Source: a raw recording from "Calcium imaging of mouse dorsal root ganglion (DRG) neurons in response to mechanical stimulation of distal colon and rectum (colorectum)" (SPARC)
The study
The authors image DRGs ex vivo, still connected to the colorectum, to study how its sensory neurons respond to mechanical stimuli (distension, mucosal shear) and to chemicals, and in which ganglia they lie.

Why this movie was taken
It is one of many recordings, not chosen for what it shows, and may be uneventful. It films an L5 DRG of a female mouse (17.5 weeks, zymosan group; the record does not explain the group). VGLUT2 sensory neurons express GCaMP6f (brighter when calcium rises). Widefield. The stimulus, read from the file name, is fluid flow along the colorectal lining; onset times are not recorded. Only a small share of a ganglion's neurons serve the colon. Top: fluorescence, reduced in size. Bottom: same field, aligned, each spot's rise over baseline relative to its surroundings (black none, white 7%), lightly smoothed; it hides field-wide changes, and focus shifts, movement or debris can light it up. Rings or crescents there during tissue shifts are probably dust on the optics. 175 frames, about 35 s (timing inferred from this mouse's other recordings); one frame in 12 kept, so brief events can be missed. Scale unknown.

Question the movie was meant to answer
Do any neurons in this ganglion change calcium during mucosal shear, and if so which, when and for how long?

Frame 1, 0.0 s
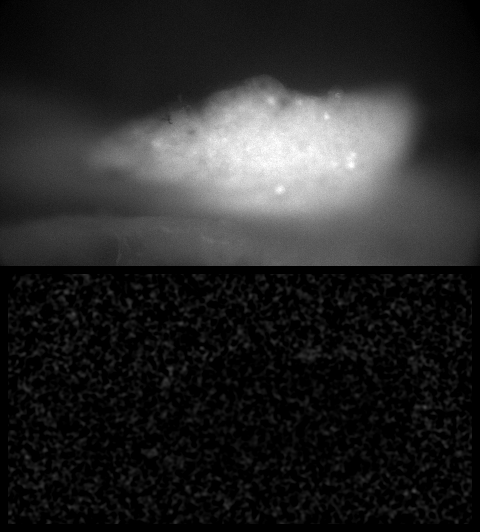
The L5 ganglion holds the cell bodies of sensory neurons that each send one axon branch to the periphery and another to the spinal cord. Few, if any, serve the colorectum: in a comparable mouse preparation with the pelvic nerve intact, only 7 of 791 colorectal neurons lay in L5, and all seven answered noxious distension rather than shear (PMC6513768). Shear along the mucosa should deform any suitable ending and open mechanically gated channels; if the depolarisation reaches threshold, spikes travel along the axon. In DRG neurons generally, spikes that invade the soma open voltage-gated calcium channels, so GCaMP6f in the VGLUT2 neurons brightens within a fraction of a second. In that study, single spikes stayed distinct at up to 4 Hz but merged into a raised signal at 8 Hz. A soma signal can therefore report firing that began far away in the gut wall.

At this moment the ganglion looks quiet. Its packed, labelled neurons merge into a broad glow because widefield collects light from many depths, and the tissue tapers at one end, probably toward a nerve or root. A few somata near the edges stand out, which could mean more indicator, higher resting calcium, poor health or simply better focus; brightness alone does not show firing. The rise map holds only fine noise and a faint patch near the upper margin, too weak and diffuse to call a neuron. Whether shear has begun is unknown.

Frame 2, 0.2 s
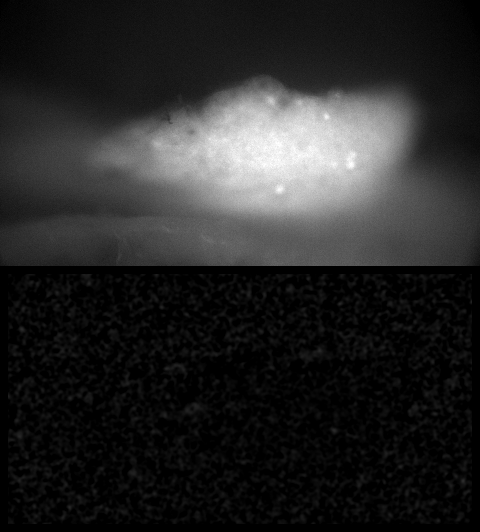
The ganglion's neurons remain quiet: no soma gains a calcium rise that stands clear of the noise. The few bright somata keep the same brightness, which fits steady indicator level or resting calcium better than a burst of firing, although 0.2 s is too short to rule out slow change. GCaMP6f rises fast enough that a strong spike burst within this interval should have begun to show in an in-focus soma. A single spike, or a cell deep in the tissue, could still be lost in the glow of its neighbours.

Toward the tapered end, a faint arc at the tissue edge and a small ring-like patch within the ganglion appear in the rise map, at only about a percent. Their shapes suggest slight tissue movement past dust rather than filled cell bodies. The weak patch at the upper margin persists without growing, so it is probably an edge effect too. Either shear has not started, or it has not yet driven detectable firing here.

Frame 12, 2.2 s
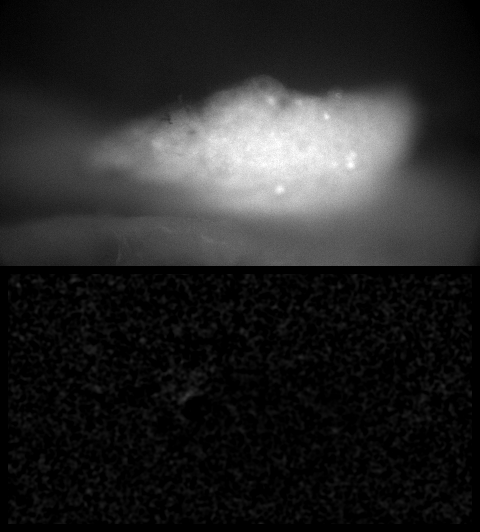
The ganglion's neurons show no convincing calcium response over these two seconds. The bright somata hold steady, including the close pair and the single cell near the opposite margin, so none of them appears to have fired a sustained burst. This interval is long enough for GCaMP6f to rise and partly decay, so the quiet now argues against strong ongoing discharge in the in-focus cells, though not against sparse spikes or activity in deep cells.

The only change lies toward the tapered end, where a streaky patch appears, fades, then returns at roughly one to two percent with a dark hollow beside it. A firing soma would more likely fill as one round spot and decay smoothly; a paired gain and loss that comes and goes suggests tissue rocking slightly past dust or a brightness edge. The tug could come from fluid or gut movement, but that is a guess. The earlier patch at the upper margin has gone, which supports reading it as an edge effect.

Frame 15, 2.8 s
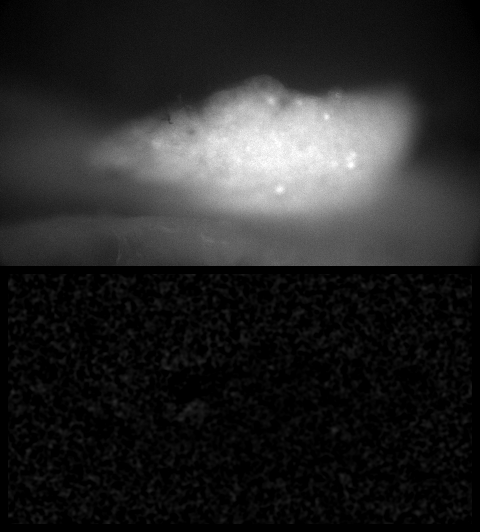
The ganglion's neurons still show no calcium response. The close pair of bright somata and the lone cell near the opposite margin keep their brightness, and no round, soma-like rise emerges elsewhere.

The tissue near the tapered end seems instead to be rocking. The streak there fades by 2.6 s, and by 2.8 s the pattern has reversed: a faint gain of about a percent fills the former hollow, and the streak's place has gone dark. Calcium clearance would let a neuron's signal sink back toward baseline, but would not hand it to the spot beside it. A small shift one way and then the other, moving the ganglion's brightness past a fixed shadow or edge, explains the swap better and strengthens the earlier reading of movement. Fluid flow, gut contraction or vibration could each tug on the attached nerve, so the motion does not show that shear has begun.

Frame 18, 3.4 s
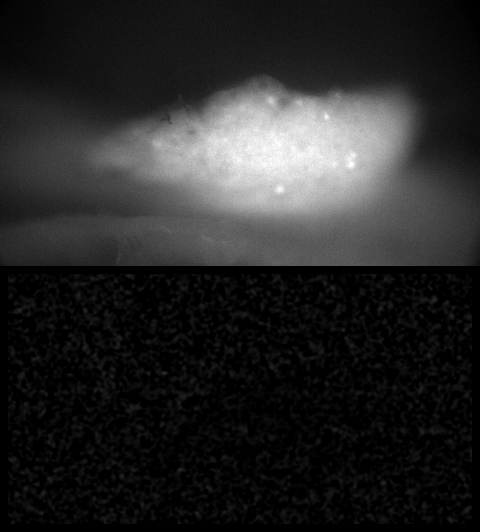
The ganglion's neurons remain without a detectable calcium response, and the tissue near the tapered end has apparently settled back to its baseline position. The faint gain there and the dark hollow beside it both persist at 3.0 s, are almost gone by 3.2 s and have merged into the noise by 3.4 s. The fade of so weak a gain could by itself pass for calcium clearance, since a small GCaMP6f signal can drop into noise within a few tenths of a second. Clearance in a soma would not also refill the neighbouring hollow at the same moment, so the paired loss supports the movement reading.

With that disturbance gone, no round, soma-sized rise is left in its place, and the close pair and the lone bright soma hold steady. Any colonic neurons in focus are therefore silent or firing too sparsely to detect, whether or not shear has started.

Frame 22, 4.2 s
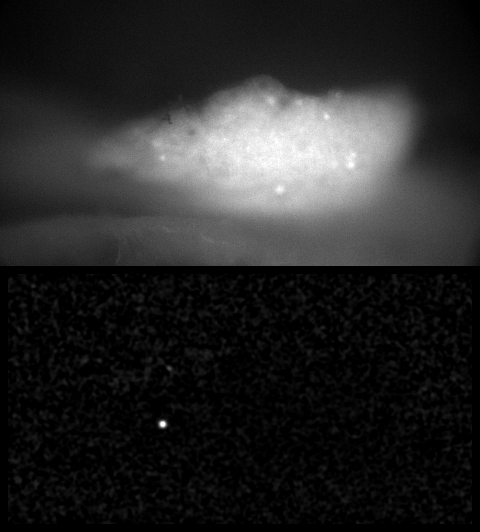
One neuron near the tapered end has started to fire, the first convincing calcium response in this ganglion. Its soma is indistinguishable from its neighbours at 3.4 s, shows a small round rise at 3.6 s, and brightens at each step until it reaches the map's 7% ceiling by about 4.2 s. It now stands out in the plain fluorescence too. The signal stays round and fixed with no paired loss, and the other bright somata hold steady, so movement or refocusing is unlikely.

A single spike would usually bring GCaMP6f to its peak sooner. A climb lasting 0.6 s or more instead suggests a spike train, with calcium entering faster than pumps and buffers remove it. Glow from out-of-focus cells dilutes the measured rise, so the cell's own change is probably larger. Shear may have recruited a colonic ending, but spontaneous firing also fits. A fainter speck nearer the upper margin, beside dark debris, is too weak to call a second responder.

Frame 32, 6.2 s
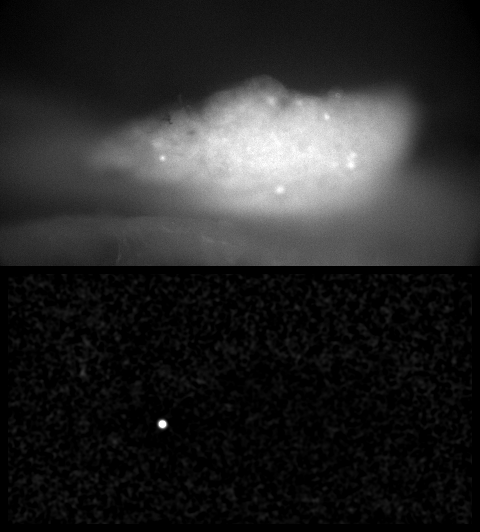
The neuron near the tapered end is still firing, or at least still holding high calcium 2.6 s after its rise began. Its calcium climbed in two steps: the soma pauses at about 15% brighter than the adjacent tissue from 4.2 to 4.6 s, then climbs again to about 29% by 5.2 s, stays there until 5.8 s and is only slightly lower at 6.2 s. The map is clipped at 7%, so it shows the later step only as a broader saturated spot, which reflects a brighter soma rather than a larger one. After a brief burst, GCaMP6f would normally have begun to fade by now. Two closely spaced volleys, or one train that quickened, would explain the steps; sustained discharge, with entry roughly balancing clearance, is the likeliest cause of the plateau, although slow clearance after a strong train could contribute.

Prolonged firing would suit a slowly adapting ending under continued shear, but spontaneous discharge or injury could look the same. No other soma clearly joins in: the speck near the upper margin fades by 4.8 s, and a patch beside the active cell at 4.8–5.2 s has gone by 5.6 s. That patch is mostly diffuse and probably slight movement, although a compact speck at its near edge leaves a few spikes in a neighbouring neuron possible.

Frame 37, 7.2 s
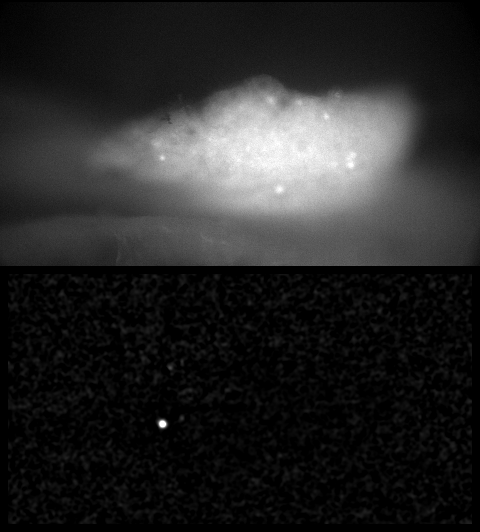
The active neuron near the tapered end still holds high calcium 3.6 s after its rise began, but that calcium has passed its peak. Its soma is now about 22–23% brighter than the adjacent tissue, down from 28% at 6.2 s and 29% before 6 s, and its clipped spot has shrunk to match. The decline, about a fifth in one second, is too shallow for a sudden stop in firing, after which GCaMP6f would normally fade markedly within a second. Spikes have more likely slowed, leaving clearance slightly ahead of entry, as in an adapting ending or a waning spontaneous train. Slow clearance after a strong train could contribute; the ganglion as a whole has not dimmed, so bleaching is unlikely.

A second, weaker neuron beside the active cell is probably firing. A soma-sized speck appears there at 6.6 s, about 3% brighter than the tissue around it, dips at 7.0 s and returns to over 2% by 7.2 s without changing place. Repeated small rises in a fixed round spot suit a few spikes in a dim or out-of-focus soma better than the streaks and hollows of movement, although the bright somata shift very slightly together at 7.0–7.2 s, so some doubt remains. Another speck by the debris at the upper margin at 7.2 s is probably movement.

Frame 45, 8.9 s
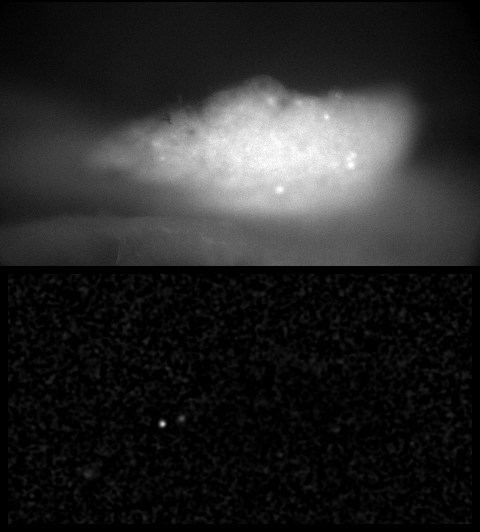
The active neuron near the tapered end is now clearing its calcium. Its spot shrinks while still clipped and drops below the 7% ceiling at about 8.7 s; in plain fluorescence the soma falls from about 22% above adjacent tissue at 7.2 s to 15% at 8.0 s and 8% at 8.9 s, when it has nearly merged back into the ganglion's glow. From about 7.6 s the excess halves roughly every second, much faster than the shallow decline before it. Firing has therefore probably stopped or slowed greatly, letting pumps and buffers outpace entry. The gradual transition fits adaptation, a weakening stimulus or a spontaneous train ending.

The weaker neighbour is now firing more convincingly. Its spot stays in place, becomes rounder and strengthens to about 4% above its surroundings at 8.2 s, dips at 8.7 s and recovers by 8.9 s, even after the streaky patch seen next to it at 7.8 s has gone. It brightens while the first cell dims, and equally close spots on other sides of that cell do not brighten, so scattered light is an unlikely cause. The uneven climb suggests sparse spikes whose calcium partly sums. A diffuse patch outside the ganglion at 8.9 s looks like movement.

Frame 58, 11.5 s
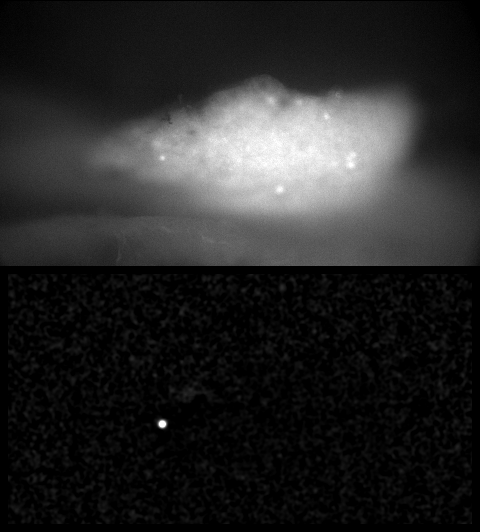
The active neuron near the tapered end has begun a second round of firing. Its calcium kept falling to about 4–5% above adjacent tissue at 9.7–9.9 s, turned upward by 10.1 s and was back at the map's 7% ceiling by about 10.3 s; by 11.3–11.5 s the soma is again about 25% brighter than its surroundings, close to its first peak. The earlier decline was therefore a pause between bursts, not a lasting end, and the recovery rules out bleaching as its main cause. The two onsets lie roughly 6 s apart. Pulsed shear or gut contractions could re-excite the ending, but intrinsic bursting would look the same; two bursts cannot establish a rhythm.

The weaker neighbour does the opposite. It reaches its strongest signal, about 5% above its surroundings, at 9.7 s while the first cell is at its lowest, halves by about 10.1 s and is gone by 10.9 s. Its rise lasted about four seconds in all, and other spots equally near the bright cell show neither its rise nor its fall, so it is a separate neuron with its own firing rather than spilled light. That it falls silent just as the first cell restarts argues against one drive exciting both alike, but a single exchange could be coincidence. The diffuse patch at 11.5 s is probably movement.

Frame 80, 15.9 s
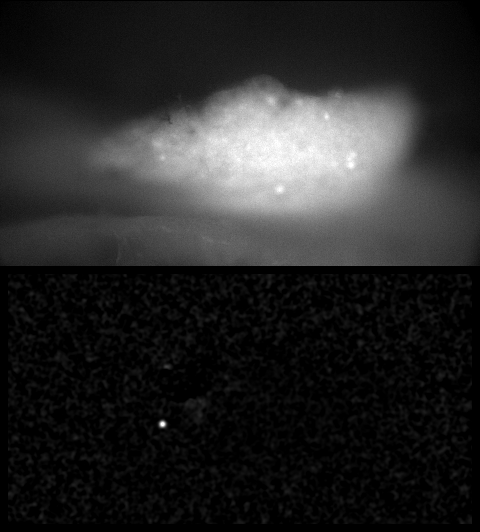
The active neuron near the tapered end is winding down its second round of firing, with calcium entry now falling behind clearance. Its soma peaks at about 27% above adjacent tissue near 12.3 s, a little under its first peak, then dims gradually: the decline stalls at about 17% from 14.1 to 14.9 s, and by 15.9 s only about 12% remains and just the centre of the spot nears the map's 7% ceiling. This response has stayed at or near the ceiling for nearly 6 s, longer than the first at about 4.5 s. A fall spread over 3 s, with a stall in the middle, is slow for GCaMP6f after an abrupt stop, so spikes have probably thinned out gradually, as in an adapting ending or a waning intrinsic burst. Mitochondrial handling of a large calcium load could also prolong the recovery, as in other sensory neurons (PMC6709205).

The weaker neighbour does not respond again, so it has not followed this second burst. The faint patch, streak and dark hollow nearby at 15.9 s look like tissue movement; no other neuron has joined.

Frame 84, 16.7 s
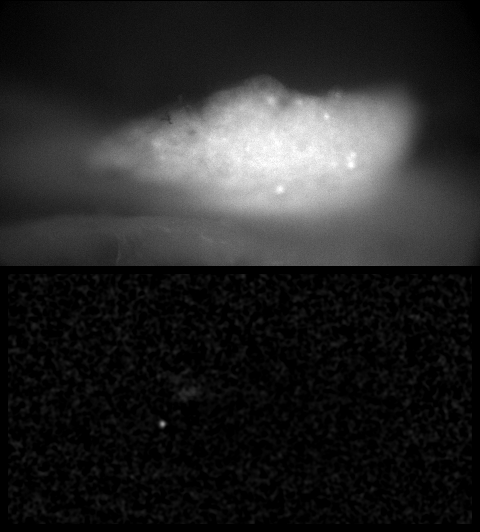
The active neuron near the tapered end keeps clearing calcium as its second round of firing ends. Its excess brightness halves in 0.8 s, from about 12% above adjacent tissue to 6%, with most of the loss by 16.5 s, and its spot in the rise map falls below the ceiling to about 4%. In plain fluorescence the soma has almost merged back into the ganglion's glow. This is much steeper than the decline before 15.9 s, so firing has probably stopped or nearly so. Clearance alone could set the pace, since in other DRG neurons calcium decays more slowly after longer spike trains (PMC6709205), though a few residual spikes could be holding it up. The first burst fell to a similar few percent before the second began, so a pause cannot yet be told from a final stop.

No other neuron joins in, and the weaker neighbour stays silent. The diffuse patch beside the active cell disappears by 16.5 s, and a faint gain appears where the dark hollow was, the same swap seen at 2.8 s. This supports tissue rocking; the active soma's steady, round fade does not share that reversal.

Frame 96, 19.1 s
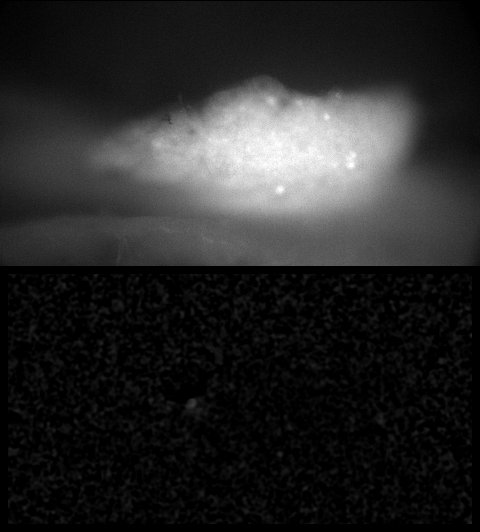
The active neuron near the tapered end has cleared its calcium and fallen silent for the first time since 3.6 s. Its signal sinks smoothly from 4–5% to about half that by 17.5 s, is barely above noise at 18.3 s and has gone by 19.1 s. A steady fall without shoulders, roughly halving every 0.8 s, is what pumps and buffers would produce once spikes had largely stopped, so residual firing now seems less necessary to explain the tail. After the first burst, calcium never got this low before firing resumed, so this second stop is more complete. No third burst follows at the earlier 6 s spacing, which argues against a strictly regular drive, whether pulsed shear or an intrinsic rhythm.

At 19.1 s a streak with a dark hollow beside it appears abruptly toward the tapered end, with faint specks at steady bright somata: the ganglion has probably shifted again, as at 2.2 s. No new neuron has clearly responded.

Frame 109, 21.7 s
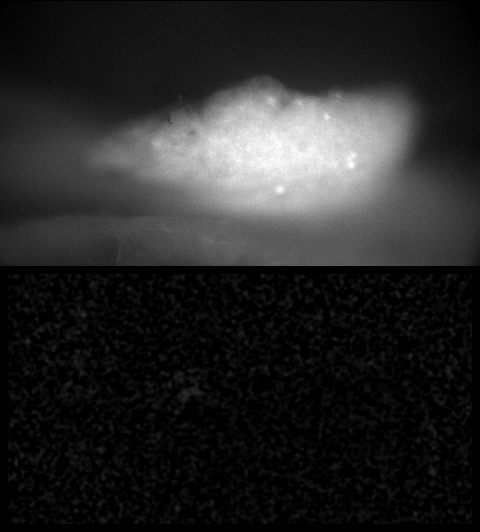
The ganglion has gone quiet again: the neuron that fired twice stays at baseline, and no other soma shows a convincing calcium rise. With its calcium cleared, even a modest new burst should show as a round spot at its old place, and none appears through 21.7 s. Its silence has now lasted over 2 s, whereas the first pause ended before calcium had fully fallen. The drive has probably ended or dropped below threshold, whether that was shear or intrinsic excitability; an adapted ending under continuing flow would look the same.

A very faint, soma-sized rise of about a percent appears at the blunt end, beyond the bright pair, from about 21.0 s. It could be a neuron's first few spikes, but it is barely above noise.

Toward the tapered end, a patch of about a percent fades by 19.5 s, returns with a different outline at 19.9 s, vanishes by 20.5 s and reappears beside a dark hollow at 21.3 s. This irregular flicker fits tissue rocking, not a calcium transient. The weak neighbour that responded earlier differed in being round, fixed and steady for seconds, and it stays silent now.

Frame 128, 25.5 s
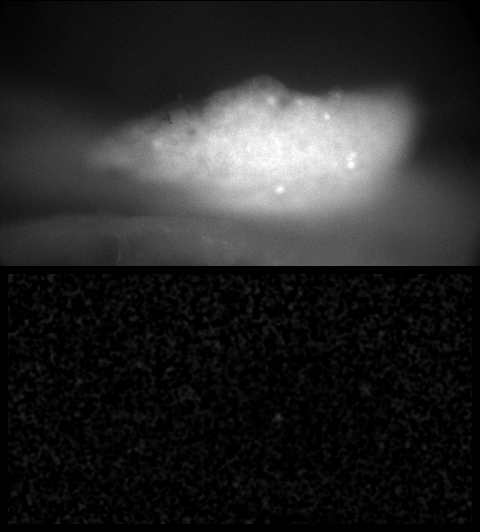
A different neuron has begun firing in brief, weak bursts at the ganglion's blunt end, beyond the bright pair. A small round spot appears in the rise map at about 22.1–22.3 s, sinks to about a percent by 23.3 s, returns at 23.5–23.7 s, peaks at roughly 4% near 24.3 s and is back to about a percent by 25.5 s; in plain fluorescence the soma gains about 6% on adjacent tissue at that peak. It halves within about 0.5 s, which fits GCaMP6f clearing after a few spikes rather than the sustained discharge inferred in the first neuron. That first neuron stays silent, so whatever excites this one is not exciting both at present. They could be endings with different thresholds or positions along the shear, but spontaneous firing fits equally well.

Tissue rocking still lights a patch with a dark hollow toward the tapered end, strongest at 23.7–23.9 s. That patch has faded when the new spot peaks, and the spot keeps its place without a paired loss, so movement is unlikely to explain it. A round, soma-sized central speck at 25.3–25.5 s, at about 1–1.5%, may be another neuron firing weakly, but it is too faint to be sure.

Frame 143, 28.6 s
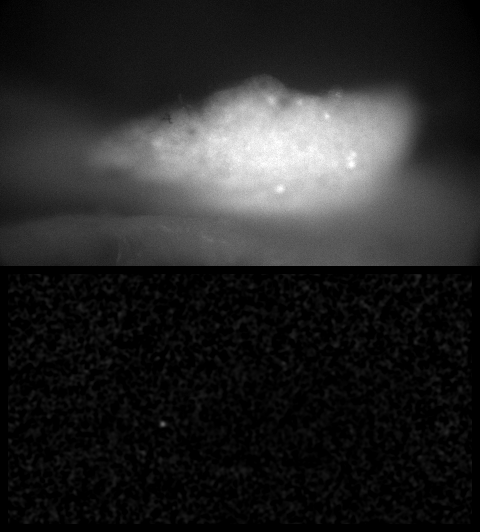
The neuron near the tapered end that fired twice has started a third, weak round of firing after nearly nine quiet seconds. The new spot is centred on the old one to within a small fraction of a soma, so a neighbour is unlikely. Its soma is at noise at 27.6 s, shows a faint round rise from 27.8 s, weakens a little by 28.2 s and reaches perhaps 3–4% by 28.6 s. Two small steps suggest a few spikes, then a few more, with calcium entry now outpacing clearance; a longer train may be opening. The nearby movement patch fades as this spot strengthens, and no dark hollow forms beside it, which favours firing.

The ending can thus still be excited, and the irregular gap weakens any simple rhythm. Renewed shear, gut movement or spontaneous firing could each have triggered it.

The blunt-end neuron has returned to baseline by 26.1 s, which fits a brief burst. The central speck stays round and fixed at about 1.5% until 26.2 s and is gone by about 26.8 s. A rise of just over a second that decays in place looks more like a few spikes in a dim or deep soma than movement, so it is a possible weak responder.

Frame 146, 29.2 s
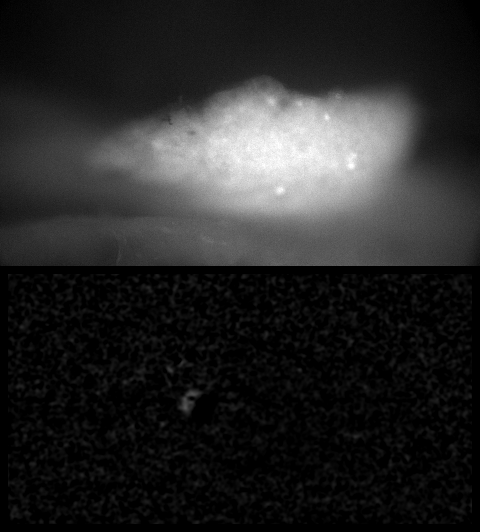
The neuron near the tapered end has probably stopped firing after only a brief burst. Its spot is still near 2.5–3% at 28.8 s, weakens at 29.0 s and is barely above noise by 29.2 s. A few spikes would admit little calcium, which pumps and buffers could clear quickly. The cell's drive was therefore much weaker or shorter this time than in its first two rounds: the peak was roughly a seventh as high. The fall, halving in about half a second, is also faster than the 0.8 s halving after the second burst, where a larger calcium load, mitochondrial handling or residual spikes may have slowed recovery; in other DRG neurons, decay does lengthen with the number of spikes (PMC6709205).

The ganglion is shifting as the signal falls, however: the bright somata move slightly together and a crescent beside a dark hollow strengthens nearby, probably tissue sliding past dust. A focus change could therefore have hastened the apparent fade. The small streaks by the debris fit the same motion, and no new neuron clearly responds.

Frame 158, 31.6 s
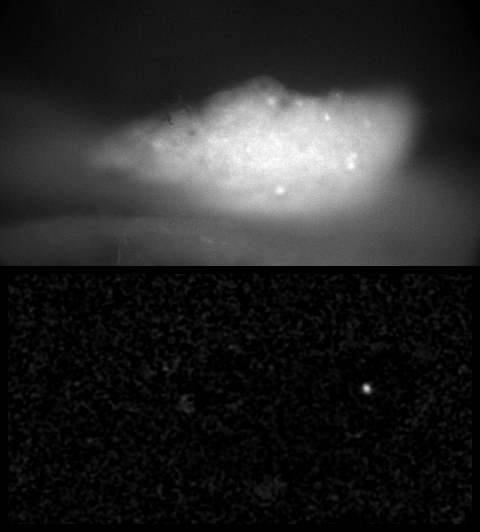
The blunt-end neuron that burst near 24 s is firing again and more strongly; the new spot is centred on the old one, so a different cell is unlikely. Its soma shows a rise from about 29.4 s, holds at about 2% in the rise map until 30.6 s, steps to about 3% at 30.8–31.2 s, then climbs to nearly 6% by 31.6 s, when it also emerges as a point in plain fluorescence, about 8% above adjacent tissue. A weak, level start followed by two steeper steps suggests sparse spikes giving way to closer spacing, so that calcium enters faster than it is cleared. Increasing shear could recruit an ending this way, but spontaneous firing could accelerate too.

The tapered-end neuron stays quiet once its last trace has faded, so the two cells still fire separately. Movement does not explain the new rise: the crescent near the tapered end waxes and wanes, and is weak when this round spot peaks. A diffuse patch at the lower margin from 30.4 s looks more like an edge effect than a soma.

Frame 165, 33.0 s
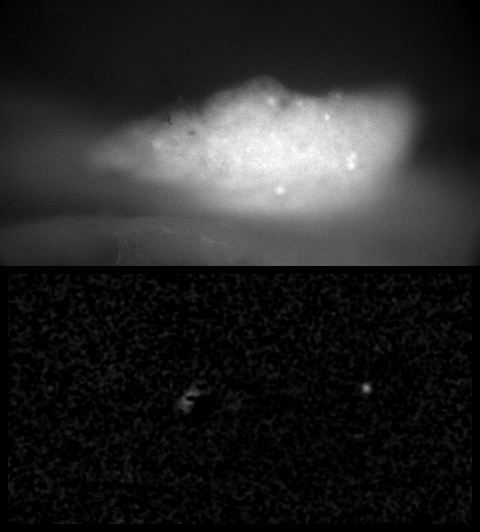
The blunt-end neuron has slowed or paused its firing and is clearing calcium. Its round signal holds at about 6–6.5% in the rise map, just under the ceiling, from 31.8 to 32.4 s, is slightly lower at 32.6 s, then falls to just under 4% by 33.0 s, when the soma no longer stands out in plain fluorescence. The brief plateau suggests that spikes held calcium entry level with clearance for rather more than half a second. The subsequent drop, by nearly half in 0.6 s, is slightly slower than this cell's decay after its peak near 24.3 s, so pumps and buffers could explain most of it with a few spikes perhaps continuing. This burst was stronger than the earlier one but still much shorter than the first neuron's discharges. A brief mechanical drive, rapid adaptation or spontaneous bursting would all fit.

Near the tapered end, the crescent almost vanishes by 32.2 s and returns with a dark hollow by 33.0 s, again fitting tissue rocking. That shift could slightly exaggerate the fade through a focus change. No other neuron joins in.

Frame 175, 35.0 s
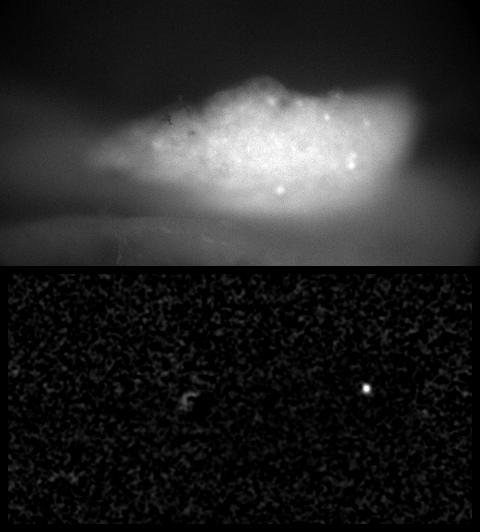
The blunt-end neuron is firing again, in its strongest detected burst so far, after only a short lull: its calcium sags to a little over 3% in the rise map at 33.2–33.4 s, never returning to baseline, levels off, turns upward by 34.0 s and reaches the 7% ceiling by 34.8 s. At 35.0 s the soma is about 12% brighter than adjacent tissue, stands out clearly in plain fluorescence and is still rising. A climb of about a second suggests a spike train adding calcium before the previous load was cleared, as in the first neuron's second round. The rise continues whether the crescent near the tapered end fades (34.4–34.6 s) or returns (35.0 s), so tissue rocking does not explain it.

The tapered-end neuron stays silent as the recording ends. It and the blunt-end cell have responded most strongly, at different times, so any shared shear drive did not excite them together. Without stimulus timing, mucosal shear, gut movement and spontaneous bursting remain possible, and how long this burst lasts is unknown.

